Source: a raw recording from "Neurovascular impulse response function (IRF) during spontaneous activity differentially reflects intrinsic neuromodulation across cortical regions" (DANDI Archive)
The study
The authors image the dorsal cortex of awake, head-fixed mice through cranial windows during spontaneous activity, and ask whether the coupling between neuronal activity and haemodynamics depends on neuromodulation. Some mice were recorded before and after noradrenergic receptor blockade.

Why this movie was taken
It is one of many recordings, from female Thy1-jRGECO1a mouse Thy1_301 (genotype listed as GRAB_NE; that sensor is not shown), 30 to 40 min after injection of the blockers. No stimulus is given. One hemisphere is shown, anterior up. Left: population neuronal calcium (jRGECO1a). Right: total haemoglobin from reflectance, a measure of blood volume. Brighter means above each pixel's clip median, darker below, so absolute levels are lost. Single cells are not resolved, and vessel artefacts can remain. The 54 s excerpt has 181 frames, 0.3 s apart; every second haemoglobin frame is interpolated. Motion and bleaching were not corrected for this clip. Pupil diameter is 18 to 20% of eye diameter throughout; whisking averages rise slightly at 26-28 s and more at 40-42 s; body movement stays near its median. Scale not recorded.

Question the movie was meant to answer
Under noradrenergic blockade, how do spontaneous calcium and blood volume vary across the cortex and over time, and how are they related?

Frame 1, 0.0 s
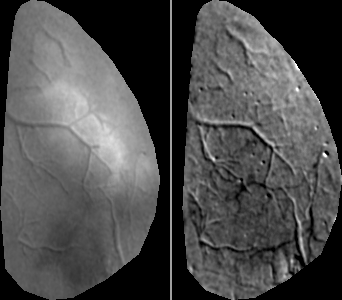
The system is one hemisphere of awake mouse dorsal cortex, where active neurons and the vessels feeding them are followed together. Excitatory neurons carrying jRGECO1a report pooled calcium entry, mostly from spiking and synaptic drive across local populations. Normally such activity releases signals from neurons, interneurons and astrocytes that relax arteriolar smooth muscle, so blood volume rises about a second or so later. Noradrenaline from the locus coeruleus acts on neurons and astrocytes and can also constrict vessels directly, so it could change both activity and its vascular consequence. With its receptors blocked, the recording asks how the two still vary together at rest.

At this moment the cortex is regionally divided. Neuronal calcium is above its clip median in an arc running from central cortex laterally and backward, probably the limb and whisker somatosensory areas, while posterior cortex, probably including visual areas, is below it. Total haemoglobin shows no matching arc: it is near its median there and modestly low over more medial and posterior cortex. If the calcium event has just begun, dilation may not have had time to follow; one frame cannot distinguish delay from weak coupling. Paired light and dark vessel edges probably reflect slight brain displacement rather than vessel diameter change.

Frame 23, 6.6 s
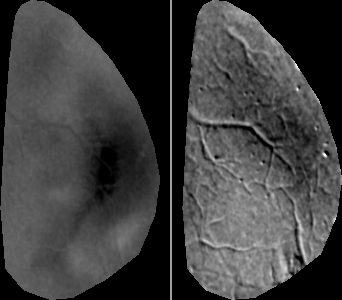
Lateral somatosensory cortex fires a train of brief population bursts and then falls quiet, while blood volume follows a slower course. The calcium arc gives way to a whisker-area patch at 1.2 s, fires again at 1.8 and 2.4 s, quiets along most of its length by 3.3 s and flares laterally at 4.5 s. Whisker cortex then stays low from 5.4 s, while limb cortex fires a patch of its own at 6.3 s. A frontal patch, probably whisker motor cortex, joins at 1.2 and 4.5 s, suggesting shared corticocortical or thalamic drive. Such alternation, with a small pupil, fits low arousal, but receptor blockade might narrow the pupil by itself, and these frames cannot show that it caused the alternation.

Haemoglobin rises anterolaterally to a peak at 1.2-1.8 s, including along fine branching vessels, probably dilating arterioles. This favours delay over absent coupling for the first arc, though activity before the excerpt may contribute. Blood volume then falls there from about 2 s although the arc is still bursting, so the match is loose. Posterior cortex goes from low to high following only modest calcium patches. Lateral haemoglobin remains low 2.1 s after the 4.5 s burst; perhaps vessels integrate over seconds and the quiet around it outweighs it, or coupling varies.

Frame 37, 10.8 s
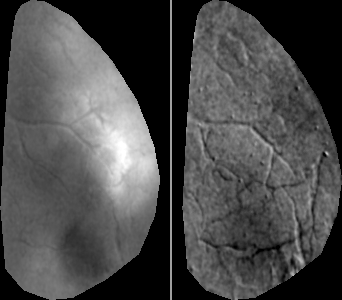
Whisker somatosensory cortex leaves another quiet period with an abrupt, synchronous burst, while vascular tone drifts on its own slower course. Population calcium there stays mostly low from 6.6 to 10.2 s. Activity meanwhile moves to neighbouring areas, with a strong patch at the posterior edge of whisker cortex at 7.5-8.1 s that peaks at 7.8 s and extends toward parietal and visual cortex. By 10.8 s calcium is high through whisker and lateral frontal cortex but low posteriorly, consistent with shared sensorimotor drive. Whisking does not rise, so the burst is probably internally generated.

Posterior blood volume falls from high at 6.6 s to low by 9.3 s and stays low. Its branching vessels darken along their length, which suggests arteriolar narrowing rather than displacement. This fall starts at 6.9 s, before the 7.8 s burst nearby, and the burst does not turn it around within 2 s, so that brief activity produced no obvious dilation there. Anterolateral haemoglobin, in contrast, partly recovers from 7.5 s, perhaps answering the limb activity at 6.3 s although whisker cortex is quiet. Slow integration or intrinsic vasomotion could explain both. The 10.8 s burst is too recent to judge its vascular response.

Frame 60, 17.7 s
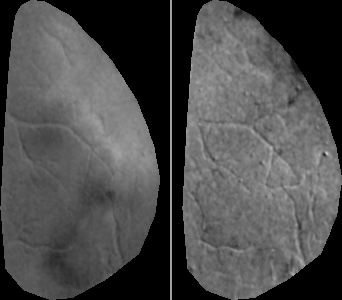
Somatosensory cortex fires a sustained train of bursts, and its vessels answer with a modest rise in blood volume. Population calcium swings on and off along the limb-whisker arc, peaking at 11.1, 12.0, 13.2-13.5, 14.1, 14.7-15.0 and 15.6 s with drops between, most clearly at 11.7, 12.6, 13.8 and 15.3 s. Probable visual patches join at 12.6, 13.2 and 15.6 s. The train then wanes, leaving only weak activity along the arc now. With no whisking increase, recurrent corticocortical or thalamocortical drive is likely, and the near-rhythmic spacing of 0.6-1.2 s resembles the slow alternation of drowsy or quiet cortex.

Blood volume is low widely at 12.0 s, then rises over frontal and lateral cortex by 15.0-15.3 s, with fine branches probably dilating. The less active cortex medial to the arc stays lower, a spatial match that favours local neurovascular coupling persisting under blockade. The rise is clearer than after 4.5 s, probably because drive is sustained, yet whisker tissue gets only about 0.7 uM above its median. Posterior recovery is already evident at 13.2 s, so it may answer the weaker visual activity of 11.1-11.7 s rather than the simultaneous patch. By 17.7 s most haemoglobin is near its median and the anterolateral edge is low, consistent with vascular tone returning as activity wanes.

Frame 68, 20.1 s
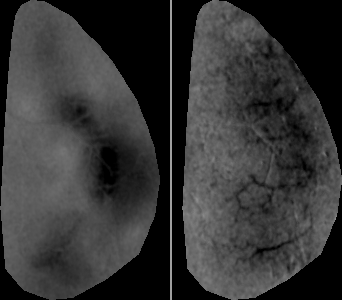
Limb and whisker somatosensory populations drop into a deep quiet period together, and blood volume falls through much of the lateral cortex. Calcium falls first at the posterior whisker edge, by 17.4-18.0 s, then in limb and medial cortex at 18.3 s while the lateral border of whisker cortex still flares, and in whisker cortex itself at 18.6 s. At 18.9 s the limb area is quietest while whisker cortex partly recovers, and by 20.1 s both are low. This staggered order suggests locally timed, DOWN-state-like loss of recurrent or thalamic drive rather than one cortex-wide switch. Medial, probably parietal, cortex is instead active at 18.6-18.9 s. Falling blood absorption would tend to raise fluorescence, so it cannot explain the calcium loss.

Haemoglobin is near median over most of the cortex at 18.0 s, then declines progressively, and branching vessels darken along their length by 19.8-20.1 s, probably arterioles narrowing as dilator drive is withdrawn. Medial cortex keeps more blood, again supporting coupling under blockade. The match is loose: blood volume starts to fall as the silence begins rather than about 2 s after it, and lateral frontal cortex also loses blood despite calcium patches there at 18.6 and 19.2 s. Activity waning since about 16 s, an undershoot after the earlier dilation or intrinsic vasomotion could contribute.

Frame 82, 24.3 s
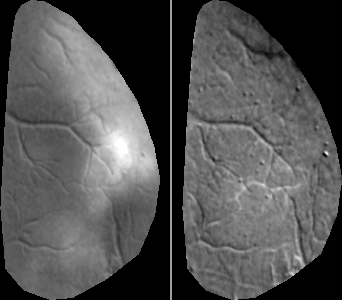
Somatosensory cortex leaves its deep quiet period through short, staggered bursts, and vascular tone recovers more slowly behind them. The loss of activity spreads along the limb-whisker arc by 20.7 s, then calcium rises there abruptly at 21.0-21.3 s and concentrates at the posterior whisker edge by 21.6 s. A focus at that edge stays active at 22.2 s while whisker cortex falls silent again, remaining low until it bursts with lateral frontal cortex at 24.3 s. Such rapid alternation suggests recurrent or thalamic UP/DOWN-like switching, without a whisking increase.

Blood volume is still low laterally at 21.6 s, then recovers by 23.7 s although whisker calcium is low, as expected if vessels are answering the earlier burst. By 24.3 s branching vessels beside the posterior-edge patch, dark at 20.1 s, brighten along their length, probably arterioles dilating 2-3 s after it. Unlike after the 7.8 s burst, this favours delayed local coupling under blockade, though vasomotor rebound could contribute. Paired edges on other vessels fit brain displacement. The new whisker burst is too recent to judge.

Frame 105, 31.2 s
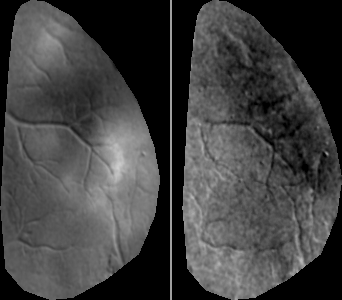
Somatosensory cortex passes from a run of bursts through a profound quiet period into a new strong burst, and lateral blood volume drains behind the quiet. Whisker populations fire at 24.6, 25.5, 26.1 and 26.7 s, dropping sharply between bursts at 25.2 and 26.4 s, and by 26.7 s the whole limb-whisker arc is active. Activity then shifts to medial and posterior, probably visual, cortex at 27.6 s, near the slight whisking rise, so a brief behavioural state change may contribute. By 28.8 s the arc is nearly silent, consistent with a DOWN-like loss of recurrent or thalamic drive. Posterior whisker cortex rebounds at 30.0 s, and at 30.9 s whisker and visual cortex burst together; limb cortex joins only weakly and is low again at 31.2 s.

Posterior-edge arterioles are widest at about 25.2 s and stay dilated to 27.0 s, then fade, but whisker tissue barely exceeds its median despite the repeated drive. Frontal and lateral haemoglobin falls from about 28.5 s and remains low at 31.2 s despite the new bursts, as expected if dilation lags activity. Medial visual tissue gains only slightly after its own strong activity and lateral visual tissue stays low. Local coupling therefore seems to persist under blockade, but with uneven gain; vasomotion could deepen the fall.

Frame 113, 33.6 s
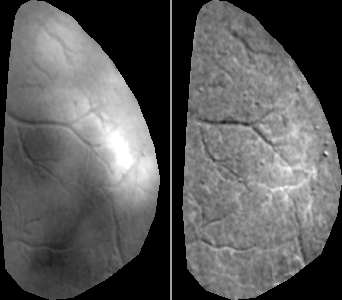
Whisker somatosensory cortex keeps firing in a train of bursts after its quiet period, and nearby vessels dilate about 2 s after the train's first strong burst at 30.9 s. Calcium flares along the whisker arc at 31.5-31.8 s with a limb-area patch, and at 31.8 s a strong band reaches through probable visual cortex. The arc fades by 32.1 s, and a focal visual patch outlasts it at 32.4-32.7 s. Whisker and lateral visual populations burst together at 33.0 s; the posterior whisker edge is silent at 33.3 s, then whisker and lateral frontal populations burst again at 33.6 s. With no whisking rise, recurrent or thalamic UP/DOWN-like switching remains likely.

Frontal and lateral blood volume is still low as the train proceeds, turns upward at about 31.8 s and returns near median by 32.7-33.0 s. By 33.3-33.6 s branching vessels over and behind whisker cortex brighten along their length, probably arterioles dilating, while neurons at the posterior edge are quiet. Their added absorption could slightly deepen that calcium dip. This repeats the response at 24.3 s, strengthening the case for delayed local coupling under blockade, although vasomotor rebound could help. Lateral visual tissue climbs from low to slightly above median by 33.6 s, but central visual cortex gains little despite its repeated strong activity.

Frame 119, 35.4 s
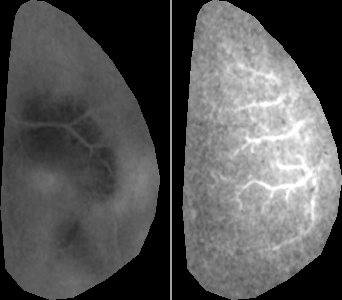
Somatosensory cortex fires two large bursts in quick succession, and its arteries answer with the strongest, most widespread dilation so far. Calcium spreads from whisker cortex through the arc and frontal cortex by 33.9 s, drops sharply at 34.2 s, and returns along the limb-whisker arc at 34.5 s. It then breaks into fading patches, with whisker cortex still active at 35.1 s, and by 35.4 s limb and whisker populations are quiet while a weak medial patch persists, again consistent with recurrent or thalamic UP/DOWN-like switching.

Blood volume instead climbs steadily. Branches over and behind whisker cortex brighten first, then those over limb and frontal cortex, and by 35.1-35.4 s one reaching posteriorly. These branches enter laterally, so they are probably middle cerebral arterioles; the tree draining toward the midline, probably venous, does not brighten above the tissue around it. Lateral tissue also fills, to nearly 3 uM above median over whisker cortex, more than medial or posterior cortex. Closely spaced bursts since 30.9 s may summate, with conducted dilation spreading upstream. Yet the equally sustained bursting of 13-16 s brought only a small rise, so drive alone does not set the size; the phase of vasomotion may add to it. The timing strengthens the case for delayed coupling under blockade.

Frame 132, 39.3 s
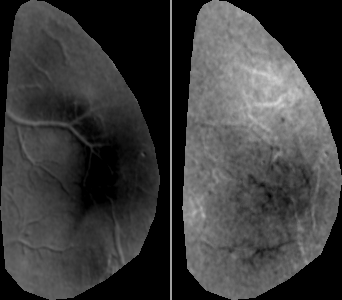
Whisker cortex falls into a deep quiet period while frontal and limb areas keep firing, and blood volume divides along the same line. Limb and lateral frontal calcium rises at 36.0 s and fades by 36.6 s as whisker cortex goes silent. Frontal and limb populations return at 37.2 s and burst at 37.5 s and again at 38.1-38.4 s, when anterior whisker cortex and a weaker visual patch join. The arc collapses at 38.7 s, limb and frontal cortex fire once more with visual cortex at 39.0 s, and whisker cortex is almost silent at 39.3 s. Local loss of recurrent or thalamic drive remains likely.

Blood volume keeps rising over limb and frontal cortex to 36.6-37.2 s, while the arterioles of the posterior whisker edge already fade from 36 s. These pass below their median at about 38.1 s, and that tissue and the posterior branch are dark by 39.3 s, probably from constriction after dilator drive ends. Frontal branches, nearer the recent activity, stay brighter. This divergence favours local coupling under blockade over uniform vasomotion, though undershoot may deepen the fall. The 38.1 s burst has had only 1.2 s to act. Paired vessel edges at 37.2 and 38.7 s probably reflect brain displacement, so the tissue-wide change is safer evidence.

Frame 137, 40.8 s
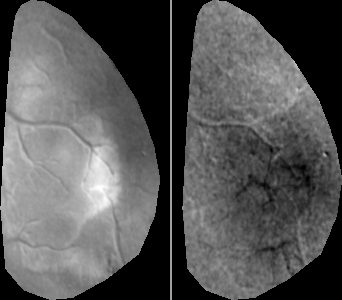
Posterior whisker somatosensory cortex leaves its deep quiet period and fires a strong burst as whisking rises, while its vessels are still constricted. Recovery is staggered: probable visual cortex bursts alone at 39.6 s, a limb-whisker strip stays silent through 39.9 s, and the posterior whisker edge flickers on at 40.2 s. By 40.8 s posterior whisker cortex is strongly active, with medial frontal cortex, probably motor, and weaker parietal and posterior activity, so more than half of the hemisphere is raised. Whisker feedback and motor drive could contribute here, unlike in most earlier bursts, but the order relative to whisking is unresolved. Low blood absorption may lift the signal slightly, yet the jump within 0.3 s is too fast for that.

Frontal arterioles fade by 40.5 s, and branches over whisker cortex darken along their length. The 38.1 s burst therefore brings no clear dilation to whisker tissue within 2.7 s; the silence after it may outweigh it, or vascular gain varies. Posterior branches are still dark, but visual tissue has begun to recover, 1.2-1.8 s after the visual bursts at 39.0 and 39.6 s. The new whisker burst is too recent to judge. Sharp vessel edges at 39.6-40.2 s fit brain displacement.

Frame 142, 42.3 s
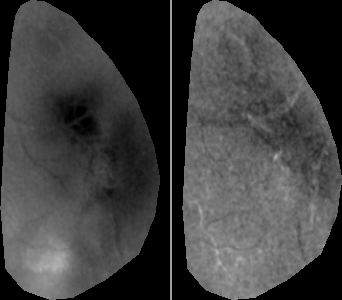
Sensorimotor cortex fragments into local on and off states during the whisking rise, while vascular tone recovers in posterior cortex and falls anterolaterally. The whisker burst fades at 41.1 s as probable visual cortex activates and limb cortex starts to fall silent. Whisker populations are mostly quiet by 41.4 s, flare focally at 42.0 s and collapse within 0.3 s. Limb silence deepens throughout, while a medial visual patch, strongest at 41.1-41.4 s, persists at lower strength. Whisking therefore brings no sustained cortex-wide activation; blocked noradrenergic drive might contribute, but this clip lacks a control. Low blood absorption cannot explain the limb calcium loss.

Dark branches at the posterior whisker edge and over visual cortex fade into near-median tissue by 42.0-42.3 s, probably as arterioles re-dilate 1.2-1.5 s after the 40.8 s whisker burst and 2.4-2.7 s after the 39.6 s visual burst. The branch over central whisker cortex stays dark, matching the weaker burst there. Frontal, limb and lateral haemoglobin falls. This opposite movement favours delayed local coupling over uniform vasomotion, although rebound could help. Brain displacement obscures vessel diameter at 41.1-41.7 s, so the tissue change is safer evidence.

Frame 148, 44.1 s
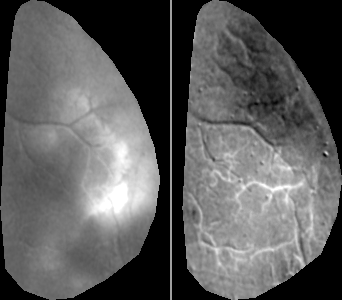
Whisker somatosensory cortex cycles from a weak flare through deep silence into a much larger burst, while vascular tone splits between posterior and anterior cortex. Calcium flares weakly at the posterior whisker edge at 42.6 s and whisker cortex falls silent by 42.9 s as limb and adjoining motor cortex recover from silence. Whisker populations fire again at 43.5-43.8 s, and by 44.1 s the limb-whisker arc is active, most strongly at the posterior whisker edge. The staggered order still fits local recurrent or thalamic UP/DOWN-like switching, now after the whisking rise.

Arterioles at the posterior whisker edge brighten from 42.6 s, through the neuronal silence, so they probably answer the 40.8 s burst rather than the new one. The posterior branches also brighten, following visual activity through 42.6 s. Both pass their medians, so this is more than recovery from constriction. Frontal and limb blood volume instead keeps falling after the limb silence, supporting delayed local coupling under blockade, although regional vasomotion could add. The largest burst is too recent to judge; dark venous edges probably reflect displacement.

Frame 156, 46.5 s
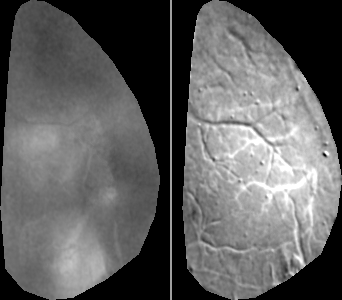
Somatosensory cortex recruits neighbouring areas into the widest bursts so far, then loses activity region by region while its arterioles dilate. Calcium spreads from the posterior whisker edge through whisker, limb and medial cortex at 44.4 s, drops almost everywhere at 44.7 s, and returns stronger at 45.0 s over most of the hemisphere. Lateral activity falls by 45.3 s while medial limb and parietal cortex stay active, and whisker cortex flares weakly at 45.9-46.2 s before fading at 46.5 s. Visual cortex pulses at 45.6 s, drops at 45.9 s and returns strongly at 46.2 s. This suggests shared recruitment but local termination of recurrent or thalamocortical drive rather than one global switch.

Posterior whisker-edge arterioles brighten further, and by 46.2-46.5 s branches over limb-whisker cortex join them, about 2 s after the burst began there. Frontal and lateral blood volume also recovers to near median, turning upward as early as 44.4 s, so rebound may contribute. The posterior branches instead fade from 45.0 s, after visual quiet from 42.9 to 44.7 s. These opposite movements again favour delayed regional coupling under blockade; the new visual activity may be too recent to have dilated its vessels.

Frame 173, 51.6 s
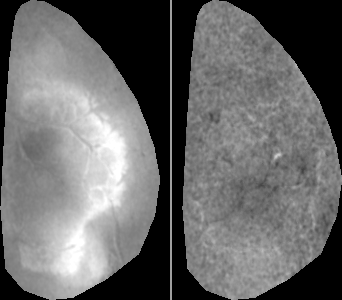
Visual cortex fires a train of bursts that somatosensory cortex joins only intermittently, while the dilation that followed the 44.4-45.0 s bursts peaks and drains. Visual calcium surges at 47.1, 48.6, 49.2-49.5, 50.1, 50.7 and 51.6 s, often 0.6 s apart. Whisker cortex is deeply silent at 47.4 s while medial frontal cortex is active. A patch just lateral to whisker cortex, perhaps secondary somatosensory or auditory, fires at 48.3 s, and whisker cortex joins the visual bursts at 48.6 and 49.5 s. Probable forelimb cortex is low at 49.8 s, and a small core is still low at 50.7 s. By 51.6 s the arc and visual cortex are strongly active, sparing a medial, probably hindlimb, patch. Linked bursting of neighbouring areas suggests shared thalamic or corticocortical drive.

Blood volume peaks at 47.4-48.0 s over frontal, limb and whisker cortex, 2.4-3.0 s after the 45.0 s burst. Whisker-edge arterioles fade before the anterior branches, and all are near median by 51.6 s, supporting delayed coupling under blockade. Posterior blood volume instead falls to near median by 47.1 s and stays flat until about 50 s despite strong visual bursts, which suggests weak or variable visual gain, or opposing vasomotion. It then climbs through 51.6 s, perhaps answering the train once drive has accumulated.

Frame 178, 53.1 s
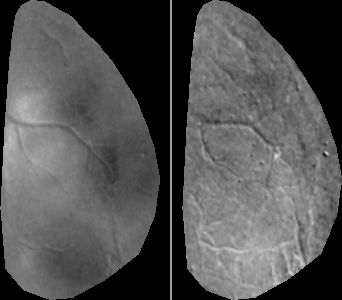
Sensorimotor and visual populations switch off and on almost together, reaching the widest burst so far, while posterior blood volume continues to rise. After the large burst, calcium falls almost everywhere by 51.9 s, leaving only whisker cortex and its posterior edge active. Limb, medial and visual cortex return at 52.2 s, and at 52.5 s activity is raised over about nine-tenths of the hemisphere. Whisker activity then fades, with medial frontal cortex and a band toward visual cortex outlasting it at 52.8 s. By 53.1 s whisker and visual cortex are below their medians while medial frontal, probably motor, cortex stays active. The wider synchrony suggests shared thalamic or corticocortical drive, followed by local termination. Such fast hemisphere-wide swings could include a frame-wide signal artefact, but areas do not all move together.

Blood volume over visual cortex keeps climbing, and tissue between whisker and visual cortex begins to fill by 52.8-53.1 s, 1.2-1.5 s after the 51.6 s burst and 2.1-2.4 s after the 50.7 s visual burst, while anterolateral cortex becomes slightly low. This fits delayed regional coupling under blockade, but closely spaced bursts leave the pairing ambiguous and vasomotion remains possible. Brain displacement sharpens vessel edges, so the tissue change is safer evidence than apparent dilation. Whisker vessels may still respond later.

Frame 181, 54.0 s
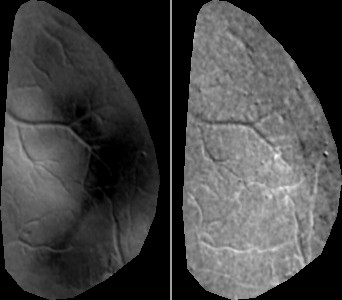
Medial cortex fires one more burst while lateral somatosensory cortex drops into deep silence, and whisker-edge arterioles dilate to earlier activity. Medial frontal, limb-parietal and posterior whisker-edge calcium surges at 53.4 s. A patch farther back, probably visual, follows at 53.7 s as the whisker edge fades, and by 54.0 s the limb-whisker arc is nearly silent. This again suggests locally timed loss of recurrent or thalamic drive. Added blood absorption could deepen the calcium dip, but the silence extends across lateral tissue whose haemoglobin stays near or below median.

Branches at the posterior whisker edge brighten along their length by 54.0 s, 2.4 s after the 51.6 s burst and 1.5 s after the 52.5 s flare. Medial and frontal blood volume also rises, so vasomotion may contribute. The repeated lag supports delayed coupling persisting under blockade, with variable regional gain; without a pre-blockade comparison, this clip cannot show what noradrenaline changes.

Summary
Excitatory populations in awake dorsal cortex set local demand, and pial arterioles adjust blood supply more slowly. With noradrenergic receptors blocked, the limb-whisker somatosensory arc fired trains of brief bursts (0-2.4, 10.8-15.6, 24.3-26.7, 30.9-34.5, 44.1-46.2, 51.6-52.5 s), usually 0.6-1.2 s apart, separated by quiet periods (5.4-7.2, 19.5-20.7, 27.6-29.7, 36.3-37.2, 47.4-48.0, 54.0 s). Frontal, medial and visual areas sometimes joined and sometimes alternated with it; visual cortex fired its own train from 45.0 to 52.8 s. Most switching occurred without raised whisking, so recurrent or thalamic drive is probable.

Blood volume moved in slow waves, high over whisker cortex near 1.8, 15, 27, 36 and 47 s, about 9-13 s apart. It fell with the 20.1 s silence, as branching arterioles darkened along their length. The same branches were dilated by 35.4 s, while somatosensory neurons were already quiet. Whisker and posterior vessels were dark by 39.3 s. At 44.1 s blood volume was high posteriorly but low anterolaterally. It peaked again at 47.4-48.0 s, 2.4-3.0 s after the strongest burst, and whisker-edge arterioles were dilating at 54.0 s.

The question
The movie answers partly. Under blockade, calcium varies within 0.3-0.6 s and by region, while blood volume varies over seconds and in broader territories. Blood volume follows calcium with a lag of about 2.1 s (correlation near 0.5 in whisker and limb cortex, above chance), and this lag survives removal of the hemisphere-wide average, so coupling is partly local. Opposite regional changes at 42.3-46.5 s agree. Coupling therefore seems to persist, but loosely and with uneven gain: visual cortex was only near chance, no clear dilation followed the bursts at 4.5 or 7.8 s, and the long train at 10.8-15.6 s raised whisker blood volume only 0.7 uM above median, against 2.9 uM after 30.9-34.5 s. A baseline clip of this mouse shows about half the calcium and haemoglobin variation and no clear 2 s lag, but the mouse was moving more, with a larger pupil, so state and drug cannot be separated. Blockade clips of two other mice show lags of 2.4-3.0 s; a later one of this mouse does not.

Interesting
1. Parts of the limb-whisker arc fell silent separately, while medial cortex stayed active at 18.9 and 54.0 s. This could be local DOWN-like states or drowsiness; head-fixed mice often fall asleep, with large blood-volume swings in NREM sleep (PMC7758068). The small pupil is weak evidence, since blockade might narrow it directly. Local silence is clear; its cause is uncertain. Laminar recordings with EEG and muscle activity, before and after blockade, could test it.

2. Lateral-entering branches, probably middle cerebral arterioles, darkened at 20.1 s and brightened at 35.4 s, while the tree draining toward the midline did not brighten above its surroundings at 35.4 s. Arteriolar tone may therefore dominate these volume changes, with dilation conducted upstream. Confidence is moderate, because displacement affects vessel edges. Two-photon diameter measurements in identified vessels, with endothelial conduction disrupted, could test it.

3. Similar trains of bursts produced very different dilations (13-16 s against 31-34.5 s), and most of the haemoglobin variation lay near 0.1 Hz. Vessels appear to integrate drive over about 3-4 s, but intrinsic vasomotion may set how much a given train can add. Confidence is low to moderate, because the clip holds only about five slow cycles. Optogenetic trains delivered at different vasomotion phases could separate these.

